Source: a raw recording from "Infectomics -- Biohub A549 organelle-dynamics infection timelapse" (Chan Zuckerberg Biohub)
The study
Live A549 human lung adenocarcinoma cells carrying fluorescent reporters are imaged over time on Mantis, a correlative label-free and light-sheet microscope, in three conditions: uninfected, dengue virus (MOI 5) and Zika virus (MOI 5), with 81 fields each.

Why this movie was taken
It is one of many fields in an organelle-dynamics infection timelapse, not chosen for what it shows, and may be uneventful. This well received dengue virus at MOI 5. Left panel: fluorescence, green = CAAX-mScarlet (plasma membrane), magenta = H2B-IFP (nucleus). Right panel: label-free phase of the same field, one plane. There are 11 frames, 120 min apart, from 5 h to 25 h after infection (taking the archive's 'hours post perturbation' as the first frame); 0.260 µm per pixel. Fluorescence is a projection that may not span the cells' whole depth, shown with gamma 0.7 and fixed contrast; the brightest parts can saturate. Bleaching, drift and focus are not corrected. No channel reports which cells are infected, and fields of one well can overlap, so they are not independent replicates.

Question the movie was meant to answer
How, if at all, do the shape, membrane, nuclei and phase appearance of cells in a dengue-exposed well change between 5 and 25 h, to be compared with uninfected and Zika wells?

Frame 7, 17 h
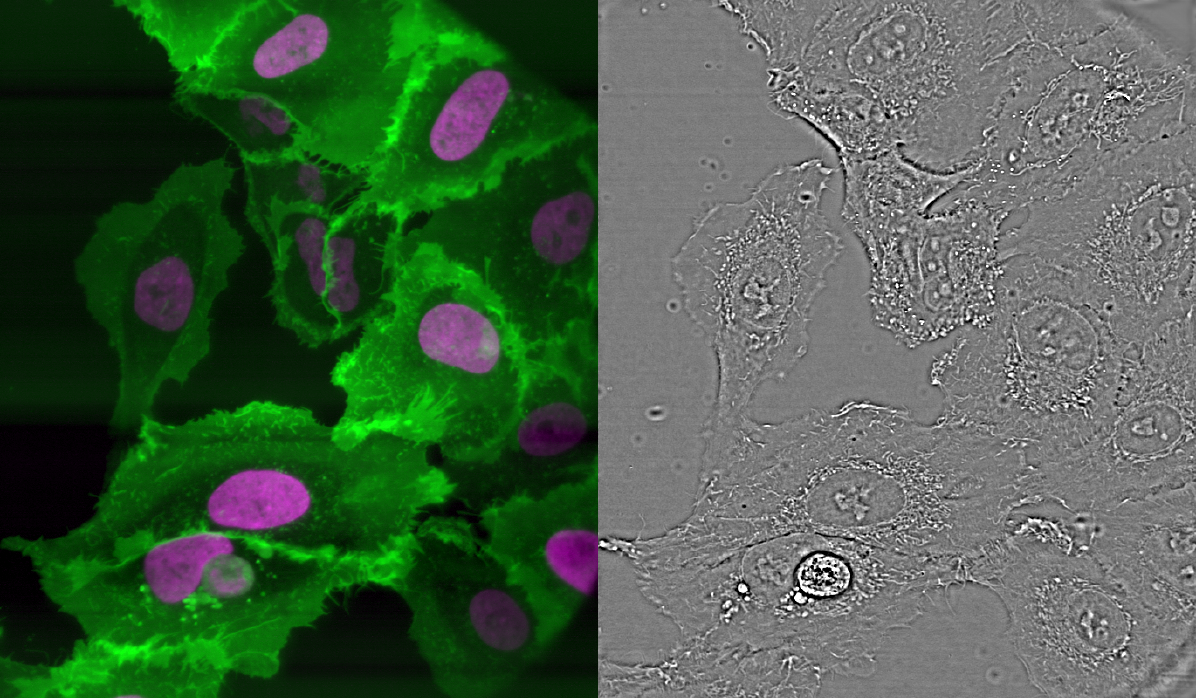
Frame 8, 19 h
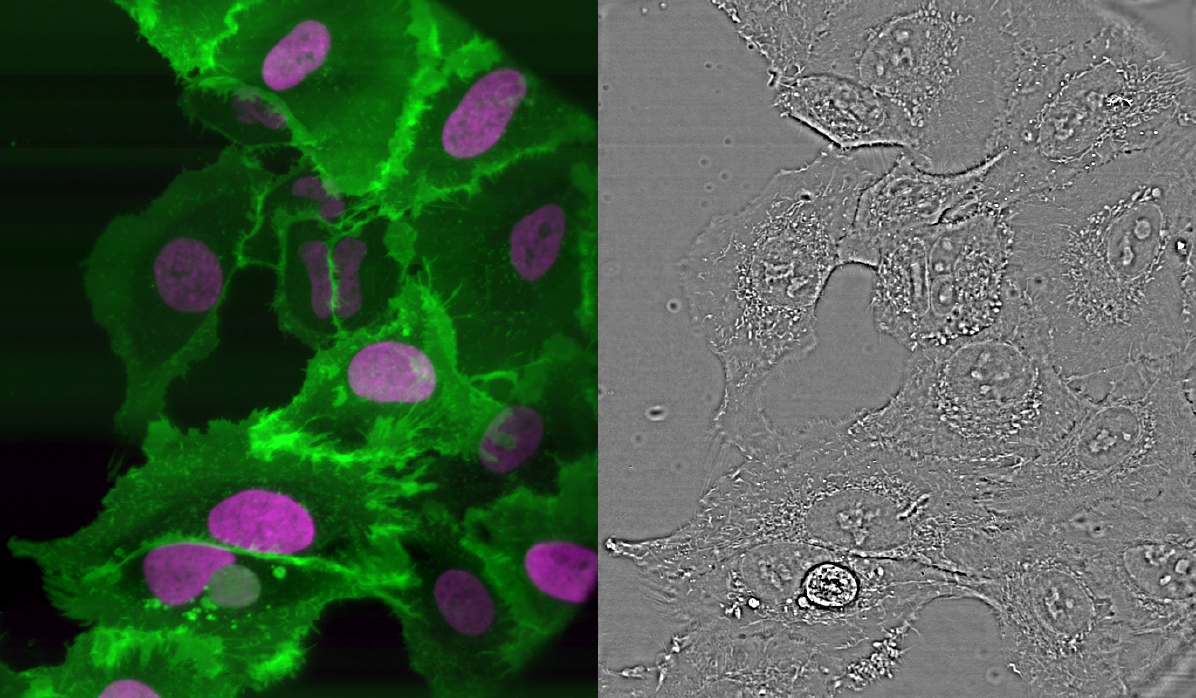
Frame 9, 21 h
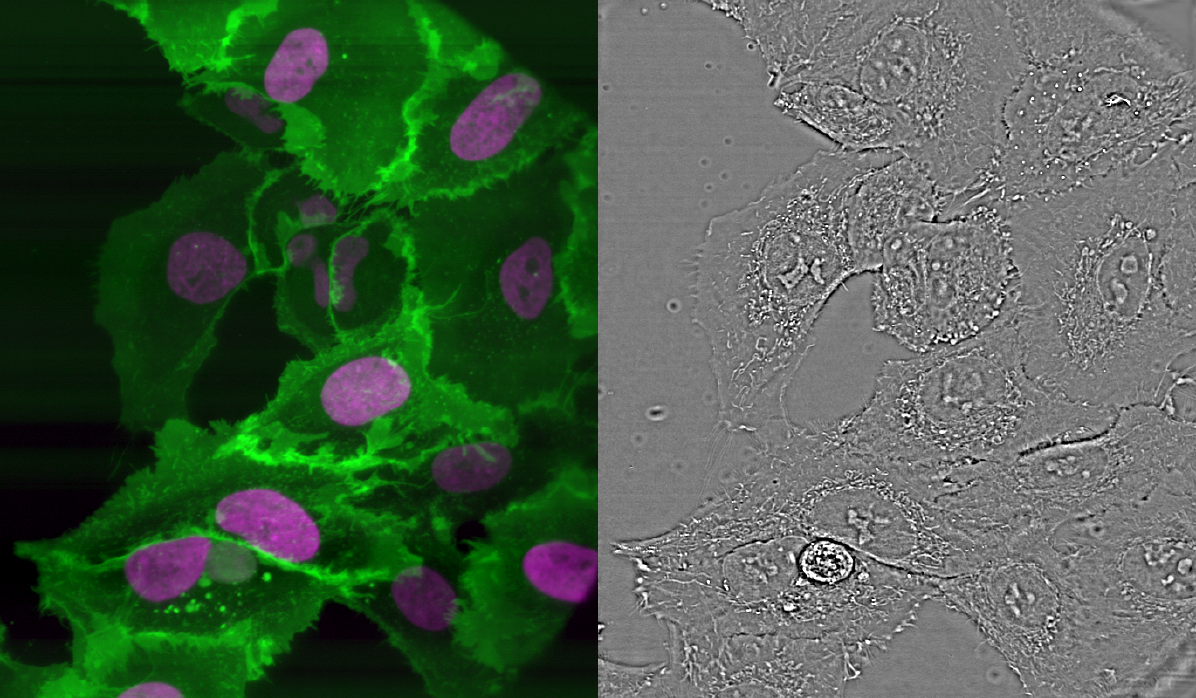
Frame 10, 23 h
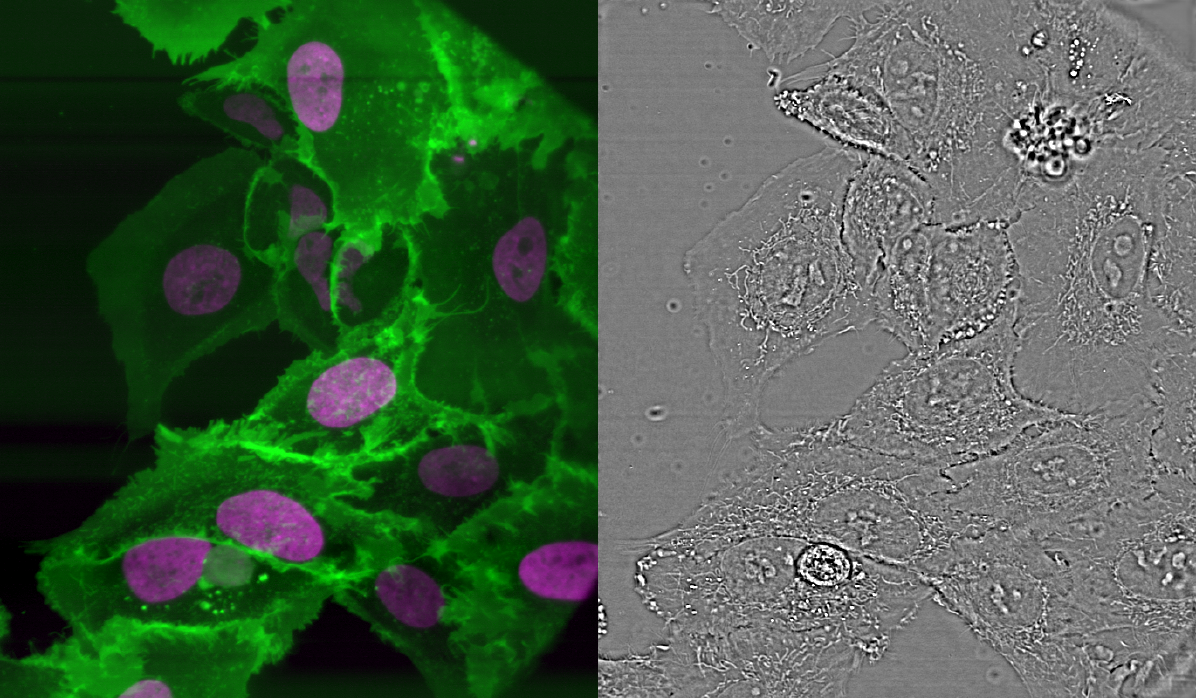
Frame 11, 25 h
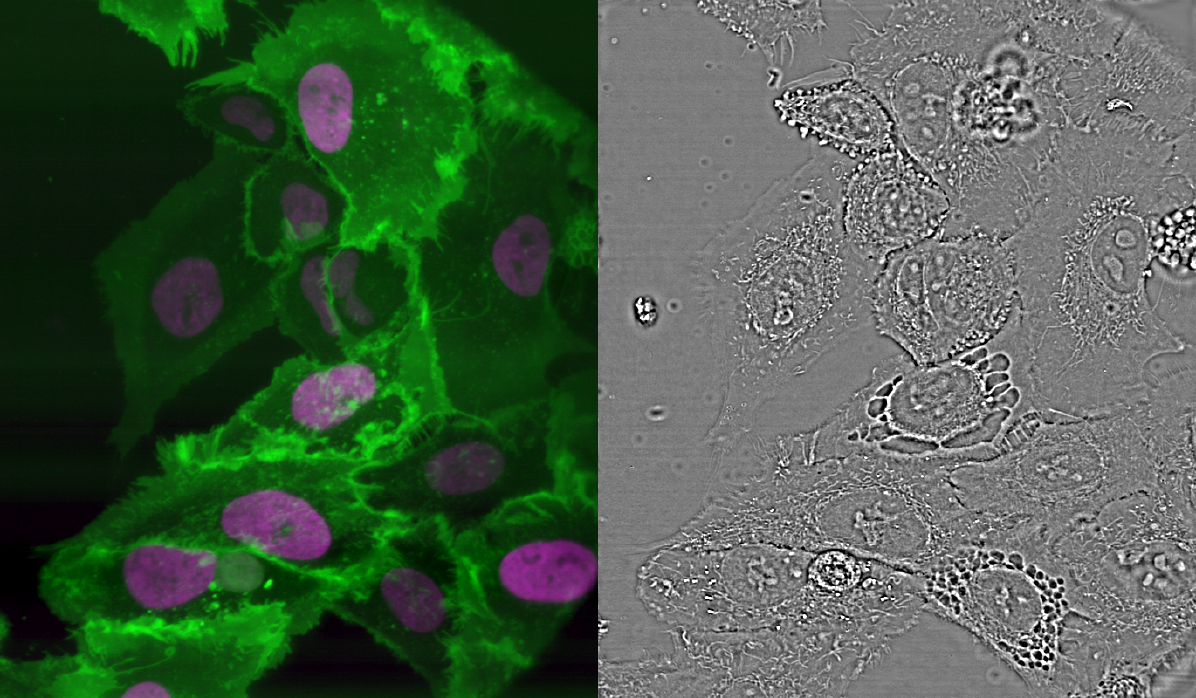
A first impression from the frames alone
Two separated cells fill with large clear vacuoles within one 2 h interval, and the cells between them do not. Seen: at 23 h neither cell holds large clear compartments. At 25 h phase shows both packed with them, large and partly elongated round the polygonal cell's nucleus, smaller and rounder in the other. Nuclei persist, although the polygonal cell's looks narrower than at 23 h. One cell has strong reporters and the other weak ones, which argues against reporter overexpression as the cause. Inference: the missing CAAX rims in the second cell may only reflect its weak CAAX-mScarlet, so the apparent difference in vacuole origin is insecure. Swollen endosomes, macropinosomes, dilated ER (paraptosis-like) or osmotic or light stress all fit. The cell-by-cell pattern could follow infection, but infection status is unknown.

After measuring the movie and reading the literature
Dengue-well cells suddenly fill with clear vacuoles
Six cells in two of three fields of one dengue-exposed well filled with large clear vacuoles late in the recording while neighbours did not, and the only one that could be followed further had lost them two hours later; whether dengue caused this is untested.

What is untested comes first: no channel shows infection or the swollen organelle, there is one well per condition, and control cells were not counted. Dengue as the cause is therefore an inference.

Seen: two cells change abruptly. At 23 h both have ordinary granular cytoplasm; at 25 h both are crowded with clear, bright-walled compartments, up to about 8 um long in the polygonal cell. Cells between them, sharp in the same plane, do not change. Both nuclei remain; the polygonal cell's loses about 15% of its projected area. The first reader's observation stands.

A second dengue field (3000) has one filled cell at 23 h and three others at 25 h. So six cells were seen, in 2 of 3 dengue fields, against 0 of 2 uninfected and 0 of 1 Zika fields in the frames viewed. That split would arise by chance 3 times in 10 and the fields share a well. One contracted Zika cell with dark holes is ambiguous. A cluster detector agreed with the positive frames and gave zero in the other 63, but it marked only 3 of the 6 cells.

The first reader could not see the most informative event. In field 3000 the cell filled at 23 h is flat, nucleated and granular at 25 h, without large vacuoles. It is 1 of 1 that could be followed; the other five appear in the last frame. Its identity rests on viewing, because the segmentation merged neighbouring nuclei, and its own nucleus was smaller and dimmer, so recovery to health is not shown. If correct, large vacuoles are not always a one-way step to death. Dying cells nearby look different, with raised bright blebs and broken nuclei.

Excerpting could matter: one phase plane is shown, so vacuoles might have left it, though the cell's nucleoli are in focus. Phase filtering may sharpen walls but cannot confine them to single cells. Two-hour sampling hides the true speed. The fluorescence projection limits the CAAX test, which was positive in 2 of 6 cells, opposite in 1 and null in 3.

The packing around the nucleus suggests endoplasmic reticulum; endosomes or macropinosomes, and osmotic or light stress in this well, remain open. The nearest work I opened is a review of Zika vacuolation as ER-derived and leading to death; dengue vacuolates blood monocytes. The record mentions no vacuoles. What may be new is abrupt, once-reversed vacuolation in dengue-exposed A549 cells. Next: blind counts in all 243 fields, reversal tracking, replicate wells, an ER marker and dengue antigen staining.

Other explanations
Cause: (a) osmotic, medium or light stress peculiar to this well, about 35%. For: one well per condition, late onset. Against: 0 of 2 uninfected fields on the same schedule; neighbours unaffected. (b) Early death, about 10%. For: dying cells in the same fields and times, polygonal nucleus shrinking 15%. Against: dying cells are raised with bright blebs and broken or lost nuclei; vacuolated cells are flat and nucleated; one reverted. (c) Reporter overexpression or optics, under 5%: strong and weak cells both affected; single-cell change among sharp neighbours.
Compartment: endosome/lysosome or macropinosome swelling, about 35%. For: fast, apparently reversible, round lumens, positive CAAX rim in 2 of 6 cells tested. Against: no rim in the other 4. Other or mixed (including mitochondria), about 20%.
Reversal: vacuoles out of the one phase plane shown, or wrong cell identity, together about 20%. Against: nucleus, nucleoli and cytoplasm of that cell are in focus at 25 h, and each neighbour is accounted for by eye. For: nuclei of neighbours merged in the segmentation, the nucleus partly overlaps a dying cell, and its third nucleolus is hidden.

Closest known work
Nearest opened: PMC6971992 (review, passages), which cites Monel et al. 2017: time-lapse and EM of extensive ER-derived vacuoles in Zika-infected cells, ending in paraptosis-like death. Same: massive vacuoles in live flavivirus-exposed cells. Differs: Zika, shown infected, ends in death; here dengue exposure, infection unknown, one reversion. Monel et al. itself (PMC5470047, id from a check's references) was not opened and may report reversals or dengue controls. PMC8121593 (passages): dengue coculture vacuolates blood monocytes at 24 h (82.5% vs 24.1% mock), TNF-alpha-linked; fixed phagocytes. PMC7508361 (passages): vacuolization and ER changes in Zika-infected myoblasts. PMC9555206 (passages): 217/247 Zika-positive neural progenitors vacuolated. PMC11581322 (abstract only): transient vacuolization by BK polyomavirus. PMC6249643 (abstract only): label-free cytopathic effects of other viruses. Left as new: abrupt vacuolation in dengue-exposed A549 cells (6 cells) and its loss in 1 cell.

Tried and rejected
Measurements against the reading: the first dark-object counter did not separate vacuolated from other frames and was discarded. The cluster detector was positive in main frame 11 and field 3000 frames 10-11 and 0 in the other 63 of 66 frames, but marked only 3 of the 6 cells (not the polygonal cell nor two at lower left of field 3000), so its zeros do not exclude milder vacuolation. By eye the uninfected fields were viewed only at frames 1, 6, 9, 10, 11, and at reduced size; Zika and 6000 also at frame 8. CAAX rim test: positive in 2 of 6 cells, opposite in 1, null in 3. Reversal: the segmentation merged neighbouring nuclei at frames 10 and 11, so one-to-one mapping rests on viewing; my earlier draft overstated it as measured. The nucleus that reverted kept shrinking (4127, 3698, 3404 px) and its H2B level fell from 84 to 71, so full recovery is not shown. Total cells per field were not counted, so no rate is given.

